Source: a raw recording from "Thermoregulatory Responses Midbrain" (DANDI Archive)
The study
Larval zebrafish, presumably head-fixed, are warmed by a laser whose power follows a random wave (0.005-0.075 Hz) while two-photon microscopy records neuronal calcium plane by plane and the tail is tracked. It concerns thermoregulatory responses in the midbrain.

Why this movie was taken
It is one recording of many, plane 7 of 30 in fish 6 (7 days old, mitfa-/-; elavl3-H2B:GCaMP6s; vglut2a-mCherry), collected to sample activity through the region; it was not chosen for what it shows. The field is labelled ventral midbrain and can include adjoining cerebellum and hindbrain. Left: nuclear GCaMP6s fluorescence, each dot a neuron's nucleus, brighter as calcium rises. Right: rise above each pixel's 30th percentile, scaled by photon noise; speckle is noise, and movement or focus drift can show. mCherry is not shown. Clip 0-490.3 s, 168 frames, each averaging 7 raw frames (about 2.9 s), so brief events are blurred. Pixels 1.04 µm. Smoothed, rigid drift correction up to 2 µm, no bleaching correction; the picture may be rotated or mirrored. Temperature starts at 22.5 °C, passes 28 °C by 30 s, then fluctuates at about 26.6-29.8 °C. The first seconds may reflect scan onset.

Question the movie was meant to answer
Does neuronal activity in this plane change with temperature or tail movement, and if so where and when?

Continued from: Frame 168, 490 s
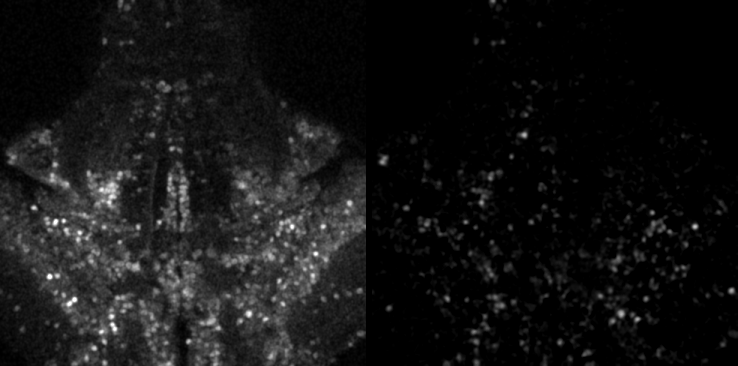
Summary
Each neuron in this slice of larval brain reports its firing through calcium entering the nucleus, where GCaMP6s brightens and then fades over seconds. Signal begins high and scattered as the fish warms from 22.5 °C and falls by about 23 s, probably through calcium settling, depth movement and some bleaching. Three kinds of activity then recur. A lateral ensemble, a tight V of nuclei with a dimmer partner at the mirror position, fires when temperature falls: weakly at 76 s, then at 117, 135-147, 176, 214, 235, 258-288, 299-302, 311-314, 332, 349-364, 420-426 and 437-455 s, fading by 470 s. A near-mirror pair of nuclei, with some midline nuclei, fires when temperature rises, for example at 109, 191, 206, 223, 323, 341 and 470 s. Signal shared by both sides peaks at 29, 115, 232, 255, 311, 329, 355 and 423 s, mostly during or just after tail movement. Another mirror pair, below the lateral tips, fires at 85-91 and 126-138 s, as the fish cools.

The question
Yes, for both, on the temperature and tail records kept with this recording. Temperature: 94% of the frames (from 59 s) in which the ensemble is active fall in cooling stretches, against 8% of its silent frames. Its signal correlates 0.74 with the calcium expected from cooling, more than with any time-shifted version of that trace, and essentially zero with temperature itself. About 30 nuclei on both sides follow cooling, against at most 11 for shifted traces; fewer, 11 against at most 8, follow warming. Most ensemble onsets (117, 173, 214, 282, 349, 420 and 437 s) come without an unusual change in the picture, so refocusing is a poor explanation. The bouts often come while the tail is still. Tail movement: 24 nuclei, on both sides and near the midline, including the row at the narrow part's base, follow it, against at most 8 for shifted traces. This link is less secure, because tail movement is known only in 10 s averages and swims also displace the brain at 29, 232, 255 and 329 s; at 115 s the tissue held its shape. These are correlations in one fish. Two other warmed fish of the dataset also contain more cooling-locked nuclei than chance, but no constant-temperature control was examined.

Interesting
1. The ensemble and the warming pair alternate: at 341-344 s the warming cells fire as the ensemble pauses, and at 352 s the reverse. They seem to encode the direction of temperature change and to adapt, since the ensemble fades while the fish stays near 27 °C. I am fairly confident of the pattern, but not whether these cells compute it or inherit it. Steps and ramps at several starting temperatures, and ablation of sensory ganglia, would test this.

2. The ensemble's two sides are closely locked (correlation 0.87), whereas the pair below the tips fires with offsets of about 6 s that change sign. Common sensory input could explain the first and commissural or slower local circuits the second. My confidence is moderate. Heating one side, or cutting the commissure, would test it.

3. The bilateral bursts mix firing with displacement. The tips fade over several frames, as calcium does, while the row at the narrow part's base drops within one. Volumetric imaging with a calcium-insensitive nuclear marker, and swims recorded bout by bout, would separate the two.

